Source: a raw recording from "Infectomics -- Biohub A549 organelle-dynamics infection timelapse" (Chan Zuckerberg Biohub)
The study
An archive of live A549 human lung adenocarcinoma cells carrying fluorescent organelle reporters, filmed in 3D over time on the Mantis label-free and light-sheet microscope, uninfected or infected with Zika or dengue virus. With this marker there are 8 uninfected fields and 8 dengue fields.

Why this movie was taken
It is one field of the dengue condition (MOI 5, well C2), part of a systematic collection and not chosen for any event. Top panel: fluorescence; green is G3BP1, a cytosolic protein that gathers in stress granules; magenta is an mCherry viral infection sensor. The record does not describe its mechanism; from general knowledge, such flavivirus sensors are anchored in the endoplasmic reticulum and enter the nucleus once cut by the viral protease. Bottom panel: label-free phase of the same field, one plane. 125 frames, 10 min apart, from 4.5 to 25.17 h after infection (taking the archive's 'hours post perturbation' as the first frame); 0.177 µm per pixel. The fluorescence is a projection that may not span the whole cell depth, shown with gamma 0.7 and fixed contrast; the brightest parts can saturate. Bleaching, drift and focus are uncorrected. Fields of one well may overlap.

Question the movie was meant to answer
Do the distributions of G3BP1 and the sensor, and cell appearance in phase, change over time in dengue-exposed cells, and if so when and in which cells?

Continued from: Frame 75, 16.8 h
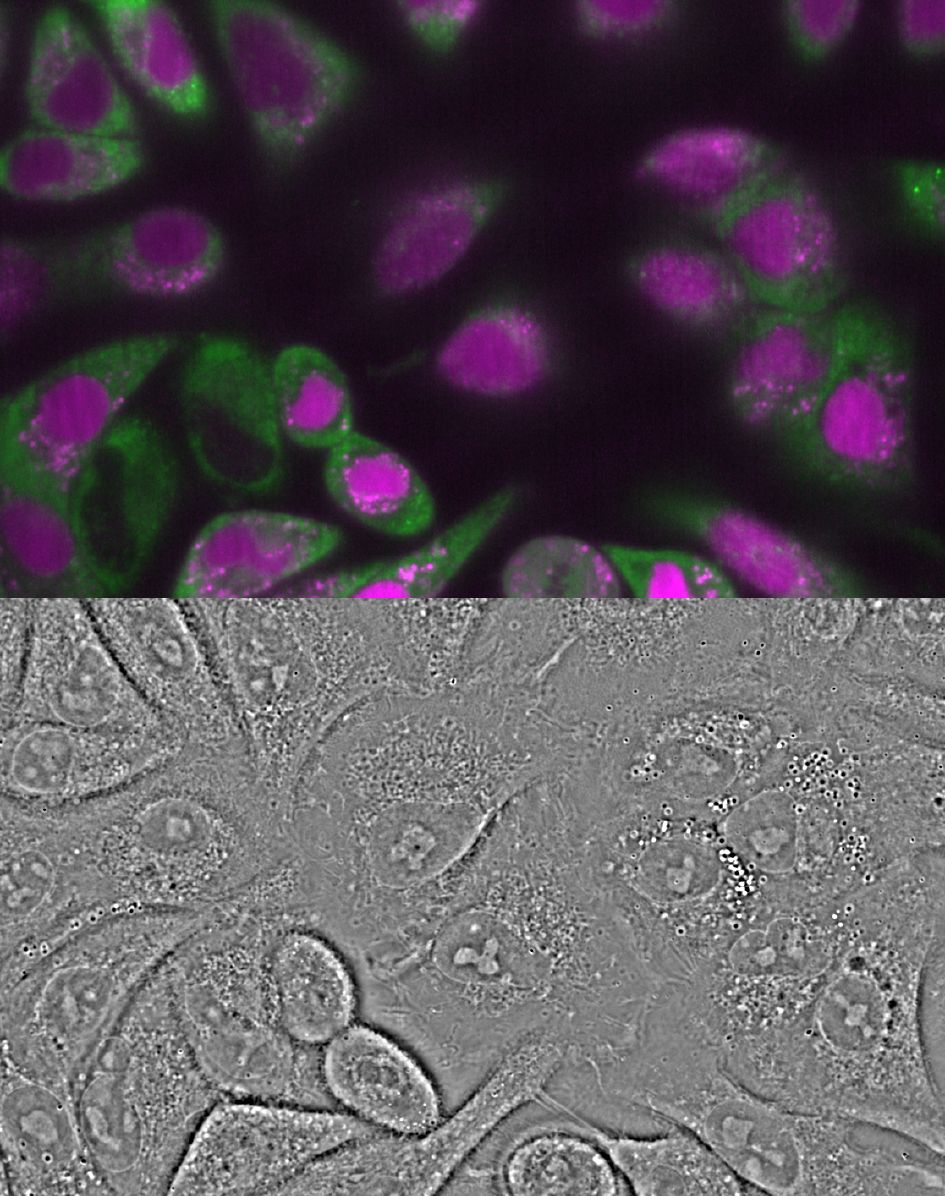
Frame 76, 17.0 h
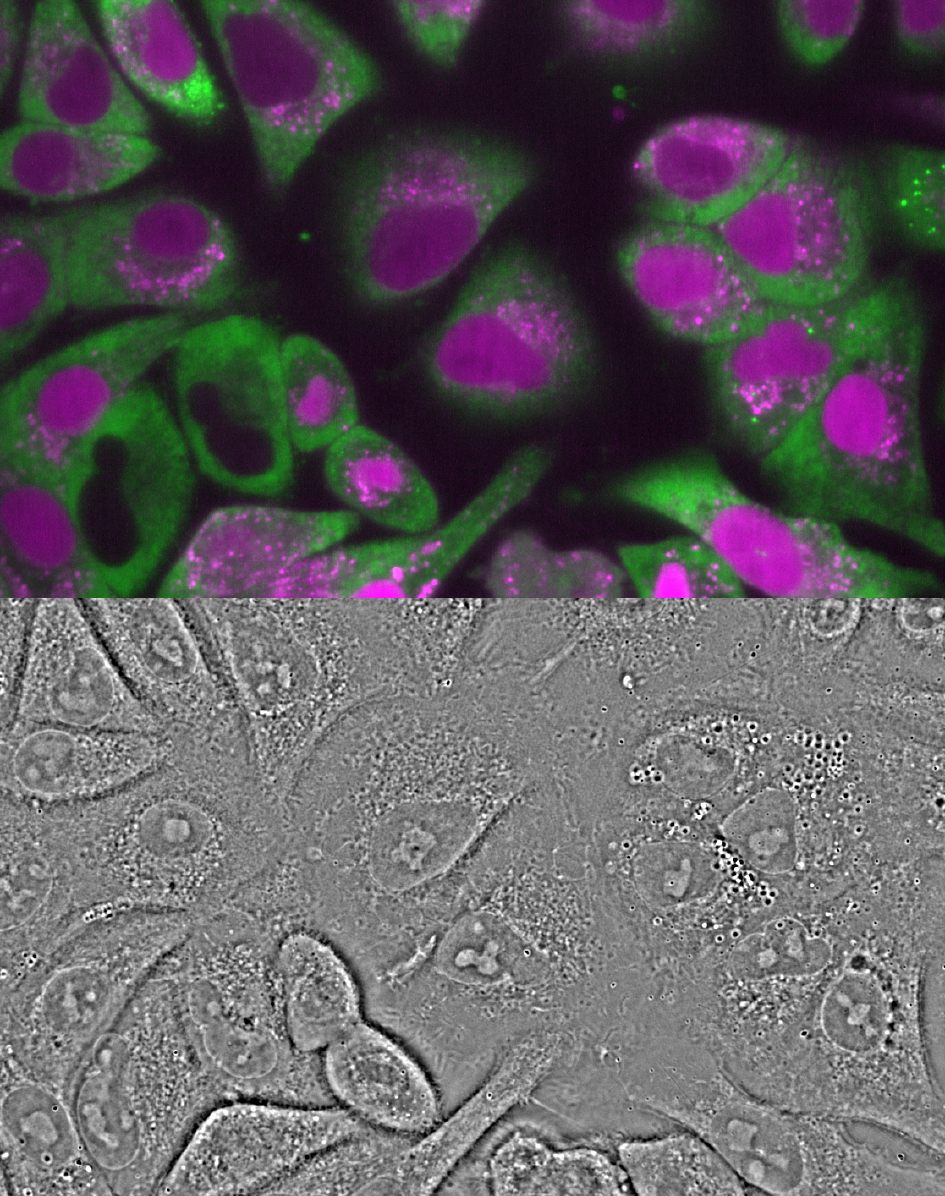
The rounded cell at the lower edge is now probably dividing. Its smooth sphere at 16.8 h has become a lobed body indented at its free surface, as expected if an actomyosin ring is pinching it while the cortex blebs. G3BP1 and sensor remain mixed throughout, with no re-formed nucleus visible, so separation and nuclear rebuilding are still to be shown.

Elsewhere, the abrupt return of flat G3BP1-containing cytoplasm and sharp nuclear borders, including in the sensor-poor pair, while phase barely changes, supports the earlier reading that 16.8 h was a focus shift. At least two G3BP1 spots are visible again in the bilobed-nucleus cell and several in the right-edge cell, so condensates probably persisted, though most cells stay diffuse.

The G3BP1-bright cell's nucleus holds as much sensor as the vacuolated cell's or slightly more, as it has since about 13.5 h. It is therefore an equally strong infection candidate, although it has no visible granules.

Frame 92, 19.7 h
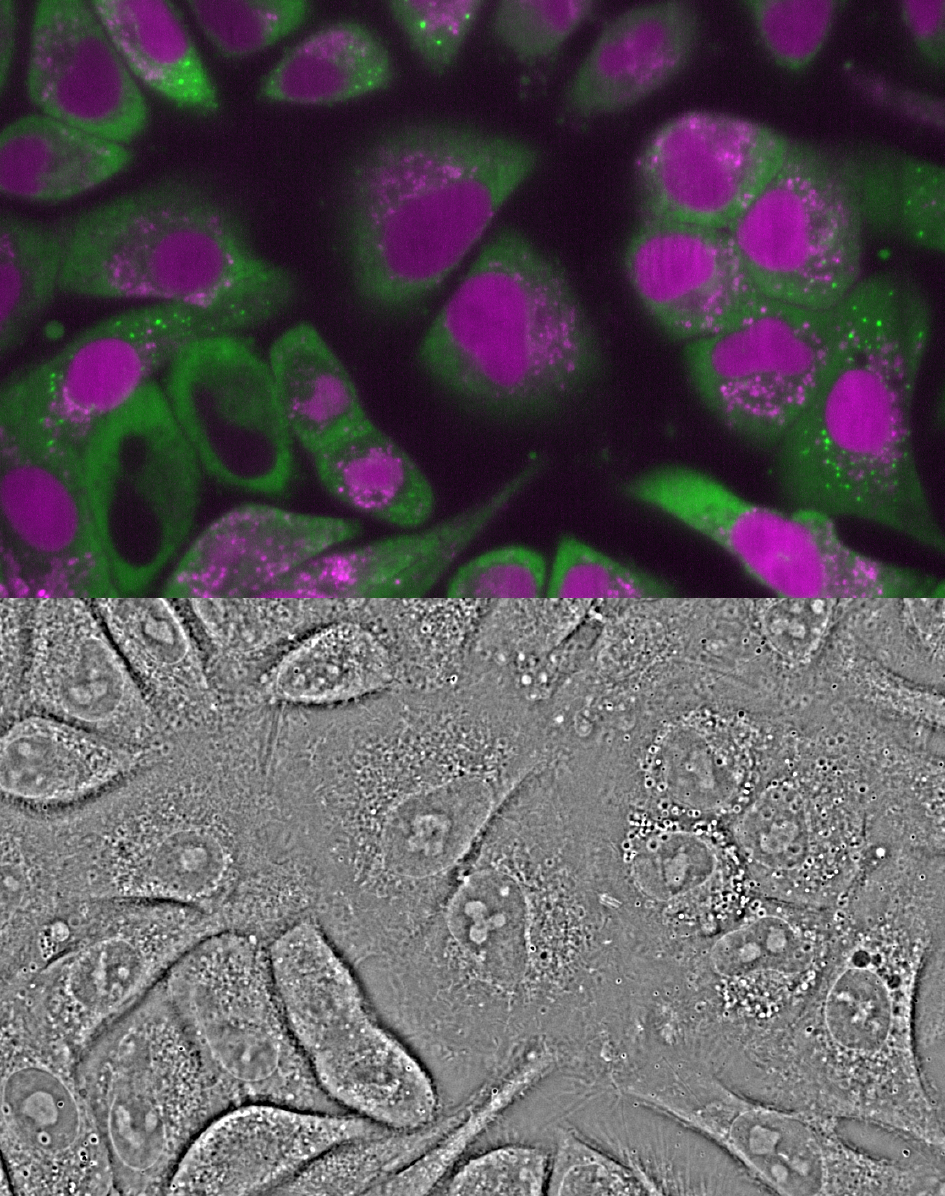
G3BP1 condensation now reaches two infection candidates, the vacuolated cell and the tapered cell. In the former, discrete spots appear by about 18.0 h and become numerous by 19.7 h, while its nuclear sensor stays on the high plateau reached near 13.3 h. The tapered cell shows a bright burst from 17.8 h, then is lost at the field's lower edge. In both, strong nuclear sensor preceded visible granules by hours. This fits late stalling of translation in infected cells. The broad cell beside the sensor-poor pair, whose nucleus is moderately bright, also gains spots by 18.8 h. The spots mostly lack sensor, and many cells stay diffuse, including the G3BP1-bright cell.

Division nevertheless continues. The lower-edge cell has cleaved by 17.2 h, and its daughters re-form nuclei by 17.5 h and spread by 18.8 h. An upper-left cell rounds on retraction fibres at 17.5 h and blebs as it divides near 18.3 h; its lower daughter has small G3BP1 spots within about an hour. A cell at the upper edge with raised nuclear sensor rounds at 18.5 h, lines up a metaphase plate and divides by 19.5 h, its daughters' nuclei regaining sensor. The slow compact daughters still bulge, but press together as their cleft flattens.

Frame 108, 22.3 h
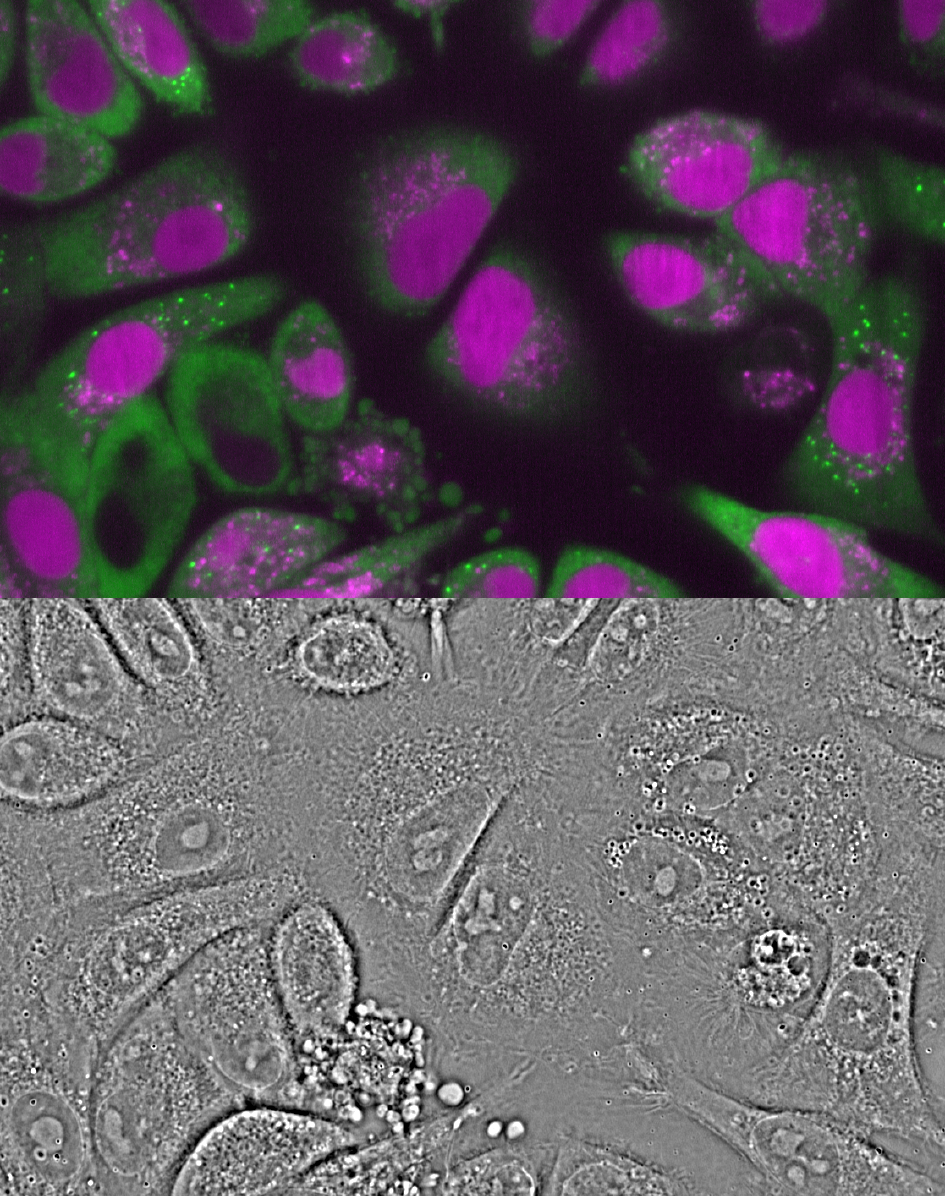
Two cells die, in different ways. The bilobed-nucleus cell at the bottom of the right cluster contracts between 20.5 and 21.0 h, leaving retraction fibres. Between 21.3 and 21.7 h it loses nearly all its diffuse G3BP1 and nuclear sensor, so this is not mitotic rounding but probably plasma-membrane rupture that lets soluble protein escape. Its sensor puncta remain in a granular remnant, supporting a separate lysosomal or aggregated pool. It had carried a few G3BP1 spots near 16–17 h, but they were no longer obvious before it collapsed.

The lower slow compact daughter, descended from the broad infection candidate, has G3BP1 spots by 20.0 h, then breaks into many blebs by 21.8 h. The blebs still hold G3BP1, so they are largely sealed, which favours apoptosis. Its sister stays intact, with bright G3BP1 clusters facing the dying cell that fade by 22.3 h.

Granules also form in the cell below the sensor-poor pair by 20.7 h. In the lower daughter of the 18.3 h division they grow to about 21.0 h, then vanish by 21.3 h, so they are reversible. The vacuolated cell survives with persistent granules, and the G3BP1-bright cell stays diffuse despite an even brighter nucleus. Granules therefore do not foretell prompt death. Nuclear sensor also rises in the remaining cluster and the lower central cell. Viral causation of either death remains unproven.

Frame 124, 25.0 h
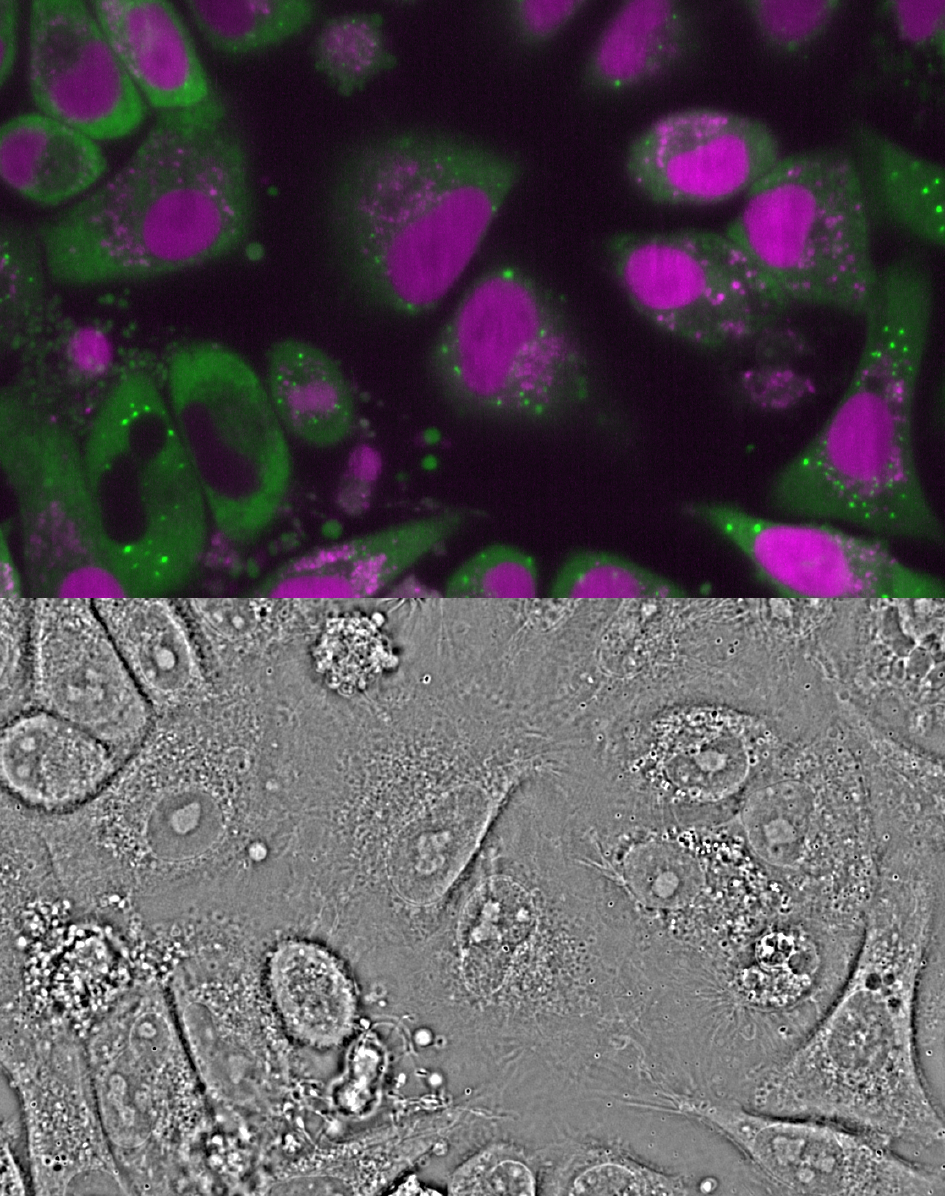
Cell death spreads, and G3BP1 condensation reaches more survivors. The cell below the sensor-poor pair, which carried granules from 20.7 h, collapses by 23.2 h into a blebbed remnant holding sensor puncta. The granule-bearing broad cell above the pair blebs by 23.7 h, leaving a compact sensor-rich body, probably its condensed nucleus, among small G3BP1-containing blebs; this resembles apoptosis. The lower daughter of the 18.3 h division follows at 24.8 h, after filling with phase-dark vacuoles from 24.3 h. Its own granules had dissolved more than three hours earlier, so a granule episode can be long over before death.

One sensor-poor cell forms bright granules at 23.7 h, in the same frame as the adjoining broad cell collapses, and keeps them, while its partner stays diffuse. Infection is unscorable there. Signals from the dying neighbour could contribute: in calicivirus infection, virus-free medium from infected cells induces similar granules in bystanders [PMC8976915]. The surviving compact daughter shows spots again from 22.7 h, both lower-edge daughters by about 23 h, and the lower central cell by 23.7 h, after its nuclear sensor had risen. The G3BP1-bright cell shows a few from about 23.0 h. Conversely, an upper-left survivor loses its visible spots, through dissolution or movement in depth. Late translational stalling fits, though viral causation remains unproven.

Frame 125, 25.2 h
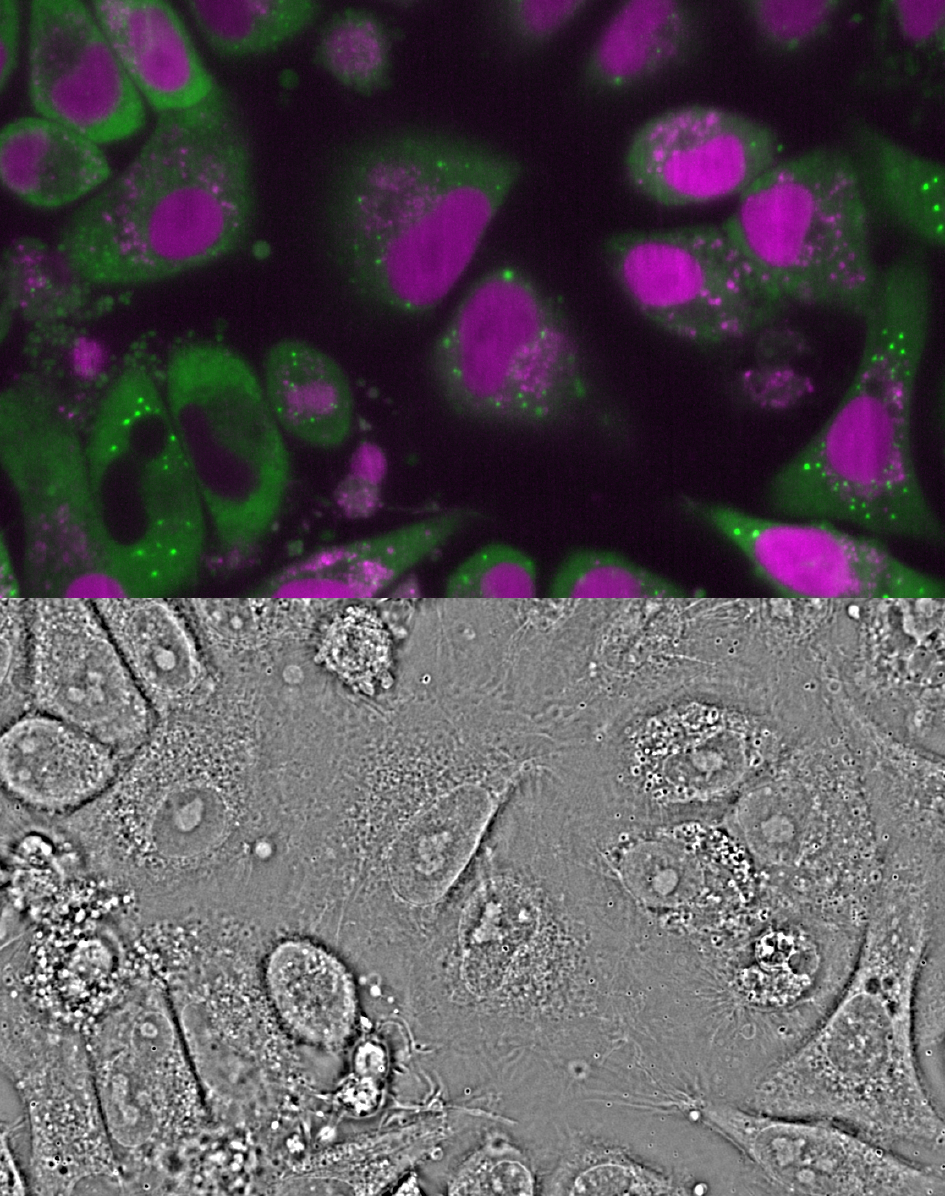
Another cell at the left edge begins to die, directly above the remnant of the broad granule-bearing cell. At 25.0 h it was flat, with diffuse G3BP1, a few small G3BP1 spots and sensor puncta. Within 10 min it pulls in and breaks into refractile blebs, some still holding G3BP1. Retained cytosolic protein suggests mostly sealed blebs and an apoptosis-like collapse, probably driven by actomyosin contraction. Its position next to a dying cell could reflect local stress or shared infection; one event cannot distinguish these.

Survivors change little. G3BP1 spots persist in the sensor-poor cell, the compact daughter, the lower central cell and the right-edge cells, while the sensor-poor partner stays diffuse. Nuclear sensor remains strong in the right cluster.

Over the whole movie, nuclear sensor generally rises first, granules follow in some cells, and deaths cluster late. Uninfected fields filmed alongside show no such nuclear rise, so time-dependent leakage is an unlikely cause and progressing infection the better one. They do contain occasional deaths and one late cell with G3BP1 spots, so non-viral stress cannot be excluded for any single cell.

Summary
Dengue's RNA is translated and replicated at the endoplasmic reticulum, where the viral protease could release the sensor for nuclear import. G3BP1 condenses with stalled mRNA when translation initiation falters. At 4.5–8.8 h, the A549 cells behave normally: they divide, re-spread, migrate and ruffle, with G3BP1 diffuse. Nuclear sensor becomes conspicuous in the tapered cell, born at the 6.8 h division, by 10.3 h, with its wedge-shaped sister following more weakly; in the vacuolated cell by 11.5 h; in the broad cell by 13.3 h; and later in much of the right cluster. Infection candidates still migrate, and the broad one divides near 15 h; its daughters' nuclei recapture the sensor.

G3BP1 spots appear in one upper-left cell by 14.5 h, then in others, including both early candidates by 17.8–19.7 h. In some cells they later dissolve. Deaths cluster after about 20.5 h, one resembling membrane rupture and several resembling apoptosis. Many sensor-positive cells survive to 25.2 h. The order fits infection leading to late translational stress, with variable outcomes.

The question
Largely answered. All three readouts change, cell by cell. Nuclear sensor is faint at 4.5–7.8 h, strong in the tapered cell and raised in the vacuolated cell at 12.7 h, and widespread by 17.0–25.2 h. G3BP1 is diffuse through 12.7 h; spots are clear in the right-edge cell at 17.0 h and in several survivors at 25.2 h. Phase shows ordinary interphase and division early, then blebbed remnants by 21.8–25.2 h.

Nuclear sensor preceded spots in both early candidates, but the match is imperfect elsewhere. Three uninfected fields show no rise in nuclear sensor and few G3BP1 spots or deaths, while a second dengue field of this well repeats all three changes. Published dengue reporters also enter nuclei from about 8 h, and not in mock-infected cells [PMC9640912]. Infection is therefore the best explanation for the nuclear sensor. There is no viral stain, and spots and deaths also occur now and then without virus, so each cell's granules or death stay unassigned. Bleaching, saturation, focus at 16.8 h and background steps near 8.3 and 16.5 h limit small intensity differences.

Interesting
1. One sensor-poor cell forms bright G3BP1 spots at 23.7 h, within the same 10 min as its neighbour's collapse, while its adjoining partner stays diffuse to 25.2 h. A signal from the dying cell, infection state or stress thresholds may explain it; bystander granules are known in calicivirus infection [PMC8976915]. The difference is clear; its cause is not. Stain for dengue NS3 and double-stranded RNA, and check spots for poly(A) RNA, eIF4G and dispersal by cycloheximide.

2. The G3BP1-bright cell stays diffuse for about nine hours after its nuclear sensor becomes strong, gaining a few spots only from about 23 h. Abundant G3BP1 may not suffice, or the virus may restrain condensation. Moderately sure of the delay, unsure of the mechanism. Challenge infected and uninfected cells with arsenite, scoring G3BP1 level and viral protein.

3. Granules and death are loosely coupled. The bilobed-nucleus cell and a daughter of the 18.3 h division lose their spots three or more hours before dying, others die with spots, and the vacuolated cell keeps spots for seven hours and survives. Granules may mark a passing translational stall rather than commitment to death. Clear in these few cells, but generality is untested. Track many cells with a caspase reporter and a translation reporter alongside G3BP1.

